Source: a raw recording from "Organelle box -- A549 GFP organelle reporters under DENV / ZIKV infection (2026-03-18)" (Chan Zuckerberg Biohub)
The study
Live A549 human lung adenocarcinoma cells, each well carrying one GFP-tagged organelle marker (six in all), were imaged in 3D every 6 h on a spinning-disk confocal: two uninfected replicate wells, one Dengue-virus well and one Zika-virus well per marker. The archive gives no dose and says only that filming began a few hours after virus was added to the infected wells.

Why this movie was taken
It is one uninfected control field (well B5), one of 16 control fields for this marker, for comparison with Dengue (9) and Zika (8) fields. It was not chosen for any event and may be uneventful. Left: GFP-tagged ATP1B3, a plasma membrane marker, as a maximum projection that may not span the cells' whole depth; gamma 0.7, fixed contrast, brightest parts can saturate. Right: label-free phase reconstructed from brightfield, one plane. Scale 0.353 µm per pixel. Only 4 frames, at 0, 6, 12 and 18 h after the first; cells can move, divide or detach unseen between frames. Bleaching, drift and focus are uncorrected. No nuclear or infection channel is shown. Fields of one well may overlap and are not independent replicates.

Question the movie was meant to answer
Without virus, how do cell number, shape and arrangement, and the level and distribution of ATP1B3-GFP, compare across the 18 h, and do they change at all?

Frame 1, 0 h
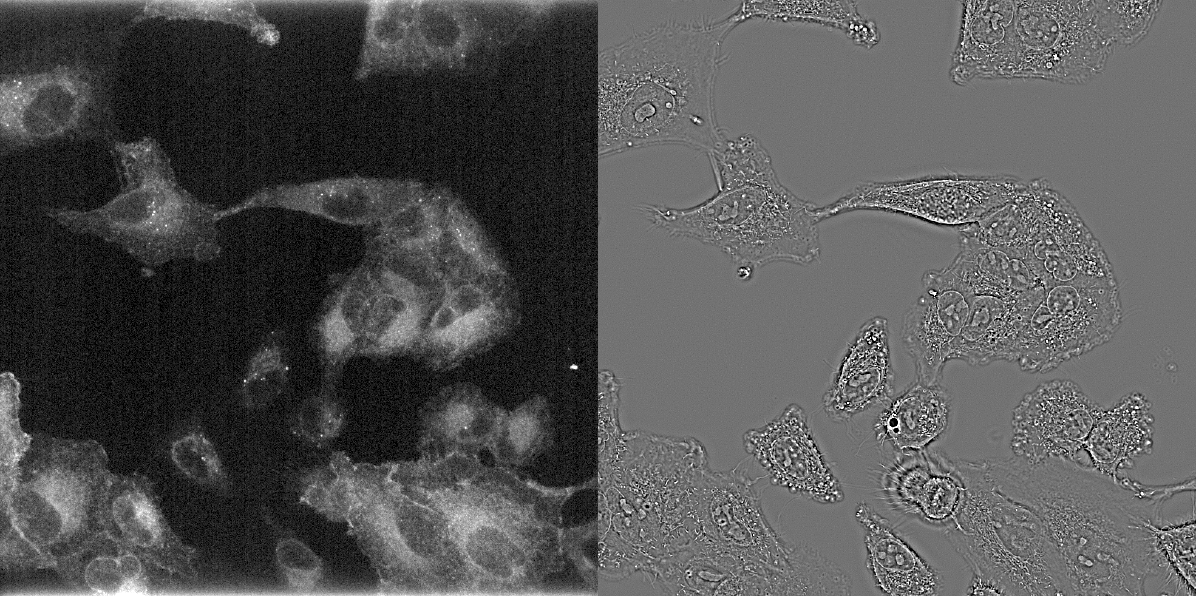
These A549 cells, an epithelial line from a human lung adenocarcinoma, carry GFP on ATP1B3, the β3 subunit of the Na⁺/K⁺-ATPase. From other work, β subunits pair with the catalytic α subunit in the endoplasmic reticulum, and only assembled pairs are exported to the Golgi and plasma membrane (PMC8192048, mostly on β1 and β2). There the pump exports three Na⁺ for every two K⁺ imported. This uninfected well sets the baseline: how far ordinary growth, movement and protein turnover alter the cells and the marker over 18 h without virus.

At the start the culture is subconfluent, with cells over roughly half the field. Cells form cohesive islands with free edges, while others stand alone or reach out tapered processes, so there is room to spread and migrate. Nuclei with nucleoli and granular cytoplasm suggest mostly healthy interphase cells. Beside the lower island, two rounded, raised bodies press against each other, still tethered by a fan of thin fibres. A pair on retraction fibres is probably a cell finishing division, its daughters not yet respread; two loosening cells are less likely.

ATP1B3-GFP marks thin lines at contacts and ruffled edges in the lower island, as expected for surface pump. Much signal is also a haze around darker nuclei, with faint nuclear rims and scattered puncta, probably ER pools and Golgi or endosomal carriers, although projection adds membrane above and below. Levels differ between neighbours, so single cells are poor baselines.

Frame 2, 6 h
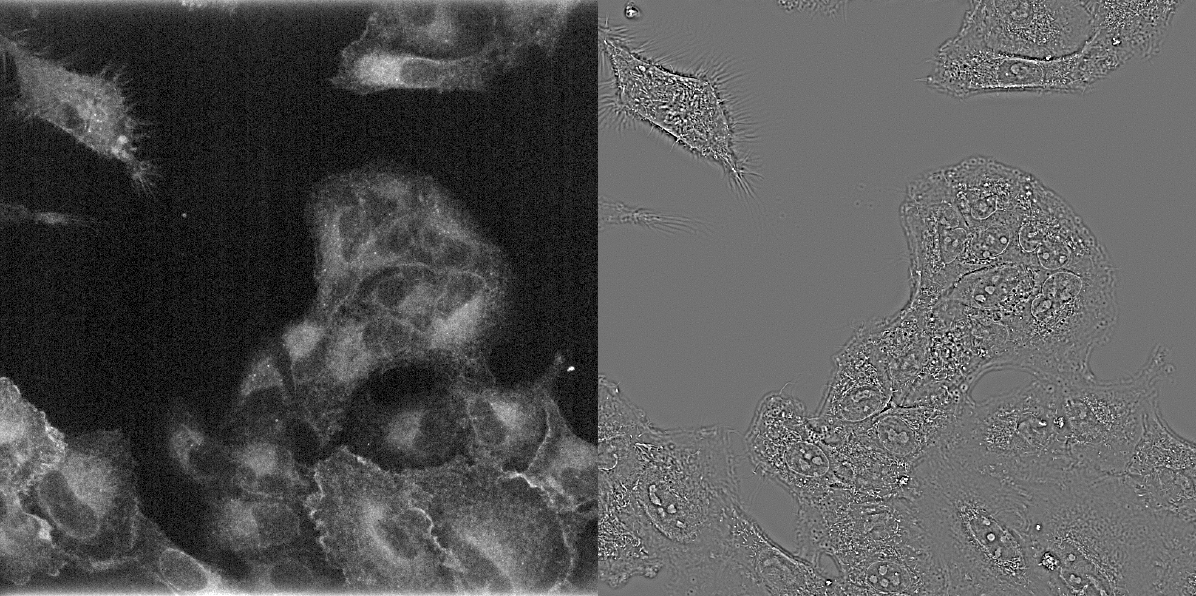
The cells are gathering into a more continuous epithelial sheet. The central island has lost its link to the star-shaped cell, and the tapered cell has either drawn into the island or left. Below, the separate compact cells have been replaced by flatter ones that join the central island to the lower cells, leaving a small hole and a wider notch toward the lower-left island. Spreading, migration and new cell-cell adhesion probably drive this. The rounded pair is gone and only flattened cells lie there, as expected if two daughters respread, though this went unseen. At the upper left, the broad and star-shaped cells are gone from their places. A contracted cell now sits where the broad cell's nucleus was, possibly that cell drawn in. It bristles with thin spikes, probably retraction fibres left as its edge withdrew, though filopodia are possible; a second process nearby trails similar fibres.

ATP1B3-GFP stands out more along ruffled borders of the lower cells, consistent with surface pump on folded or overlapping membrane. Compact patches beside many nuclei fit a Golgi-region pool. One large, flat cell is dim except for such a patch. It lies where one of two compact cells sat at 0 h and is probably that cell spread over about 1.6 times the area. Its total signal is hardly changed, so spreading may have thinned the marker.

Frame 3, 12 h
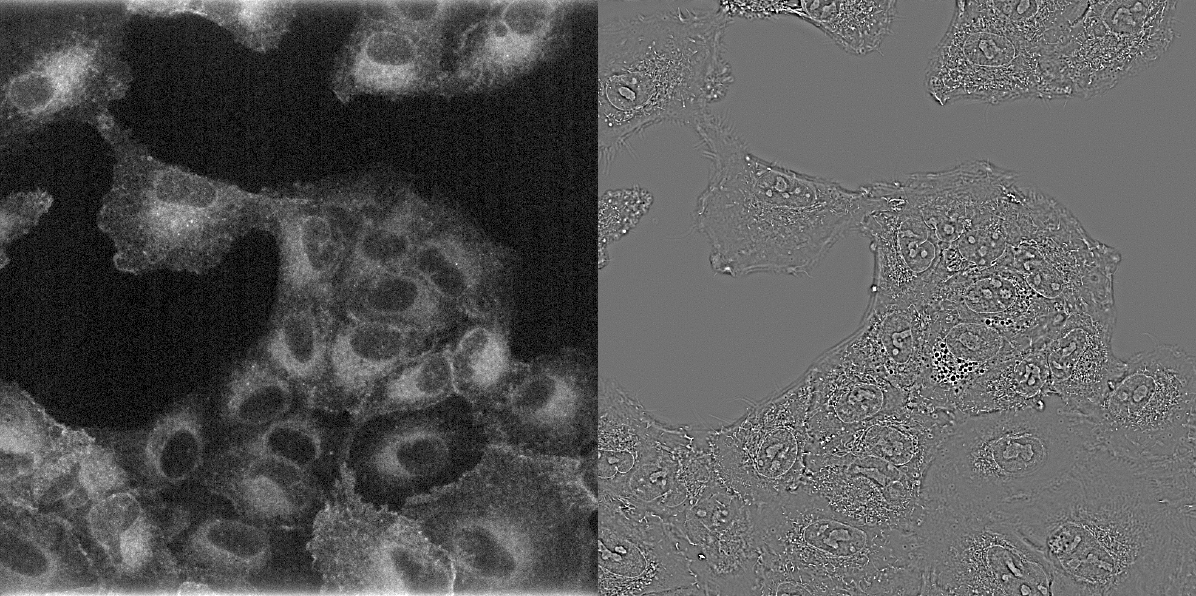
The uninfected cells keep knitting into one epithelium while remaining motile at its free edges. The central and lower-left islands now meet, closing the gaps left at 6 h. In the upper left, the spiky, contracted cell is no longer recognisable. A well-spread cell lies there, linked by thin processes to the island and to a broad cell with a ruffled edge. The broad cell's nucleus holds one large bean-shaped nucleolus and one small one, as did the broad cell of 0 h, so it is probably the same cell. If so, the spiky cell at that spot was perhaps this cell withdrawn, and its retraction was reversible. The well-spread cell could instead be the respread spiky cell or an incomer.

ATP1B3-GFP now forms clear crescents and rims around dark nuclei, suggesting a perinuclear ER pool as well as the Golgi-region pool proposed earlier. Nuclear signal is about 0.36 of that around it, against about 0.45 at 0 and 6 h; a different imaged depth could do this, so it need not mean the pump has left the surface. Frayed lower borders still carry marker. The large dim cell has spread further, to about 1,150 µm², yet is about half as bright as an equally broad neighbour, so thinning alone does not explain its low level. One island cell is packed with dark, round inclusions, possibly lipid droplets or vacuoles; adjacent cells hold a few.

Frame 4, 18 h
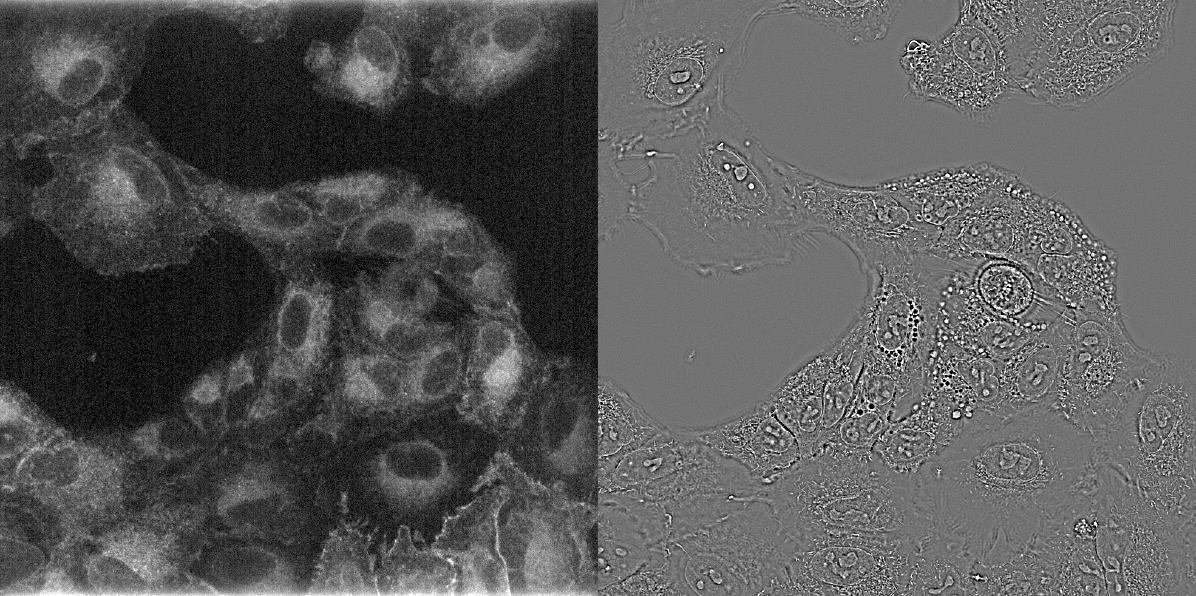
The epithelium is still rearranging rather than settling. The well-spread cell and the upper-left cell have moved toward each other, each nucleus by about 15 to 20 µm, and their thin link is now a broad contact. Island cells stretch toward them in a tapered bridge, with fine fibres along the concave edge suggesting traction or retraction. Along the island's lower-left border, six smaller nuclei now sit in a band where three larger ones lay at 12 h, so unseen divisions are likely, though incoming cells could contribute. A rounded cell about 20 µm across sits within the island on taut fibres. It shows no nuclear outline, a granular central cluster and a marker-poor centre, so it is probably in mitosis, with chromosomes displacing the marker; without a DNA label, death or detachment is not excluded.

ATP1B3-GFP keeps its perinuclear haze and nuclear rims, supporting an ER pool, while jagged lower-right contacts carry stronger lines, consistent with surface pump on folded or overlapping membranes. The large dim cell stays dim. Dark inclusions now crowd an elongated nucleus nearer the island's edge. Its nucleoli match the cell there at 12 h, which held only a few, so this neighbour has gained them or they have gathered into view. Bright, round inclusions also appear along the outer margin and between island cells.

Over 18 h, uninfected cells thus change shape and contacts substantially, while marker levels vary between cells without a clear field-wide shift.

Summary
These uninfected A549 cells behave as a motile, loosely organised epithelium. Cells adhere to neighbours, spread into free space and exchange contacts, while ATP1B3, from other work, is made and assembled with the α subunit in the ER before reaching the surface (PMC8192048, on β subunits generally).

At 0 h, cohesive islands stood among solitary cells, and two rounded, apposed cells were probably finishing division. By 6 h, flatter, contacting cells had nearly filled the space below the central island, and one upper-left cell was contracted and spiky, probably on retraction fibres. By 12 h, the central and lower-left islands had joined and well-spread cells again occupied the upper left; one had the nucleoli of the broad cell seen there at 0 h, so that cell probably persisted or returned. By 18 h, a broad bridge linked them to the sheet, small nuclei were packed along the island's lower-left edge, and one rounded cell, probably mitotic, sat within it.

Throughout, ATP1B3-GFP combined intracellular haze with patchy surface signal at ruffled borders. Nuclear rims, faint at 0 h, were clearest at 12 and 18 h, supporting an ER pool, though depth may contribute.

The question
Partly answered. Without virus, cell shape and arrangement change substantially: scattered islands (0 h) become a more connected sheet (6–12 h) that still remodels at 18 h. Cells cover about 53, 55, 61 and 67% of the field at successive times. Nuclei counted by eye number roughly 28 to 29 through 12 h and 33 at 18 h, uncertain by a few, so spreading probably fills space as well as added cells. Probable mitotic cells and the doubling of nuclei in one band point to division, but migration across the field edge cannot be separated from growth. Two other control fields, one from this well and one from the replicate well, also filled in, from about 53 to 73% and 67 to 96%.

ATP1B3-GFP shows no sustained rise or fall: its mean over cell-covered area stays within about 11% of the starting value, and within about 10% in the other two fields. It stays both intracellular and at borders, and differences between neighbours exceed any field-wide trend. The clearer perinuclear rims at 12–18 h cannot be called redistribution, because focus and projected depth may differ. Three fields from two wells cannot define the full control range or any viral effect.

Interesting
A large, flat cell stays dim at 6, 12 and 18 h. It is probably a compact cell of 0 h, and in rough outlines it spreads from about 530 to 1,350 µm² while its total signal does not fall, so thinning explains part of the dimness. An equally broad neighbour is about twice as bright, so lower expression or faster turnover probably contributes. Volume-corrected imaging, or sorting and regrowing dim and bright cells, would separate these.

Strong ATP1B3-GFP lines recur at jagged lower-right borders but not at most island contacts. Overlapping or folded membrane is likely; local enrichment is possible. Full z-stacks with a general membrane dye would separate them.

Dark inclusions pack one island cell at 12 h and surround an elongated nucleus at 18 h, when bright round inclusions also appear nearby. Matching nucleoli show that the elongated nucleus belongs to a neighbour that held few at 12 h, so they became conspicuous in a second cell rather than being carried by one moving cell. Focus can reverse phase contrast, so dark and bright bodies may be alike. Lipid droplets or vacuoles are both plausible. Neutral-lipid and lysosomal dyes with frequent imaging would decide.

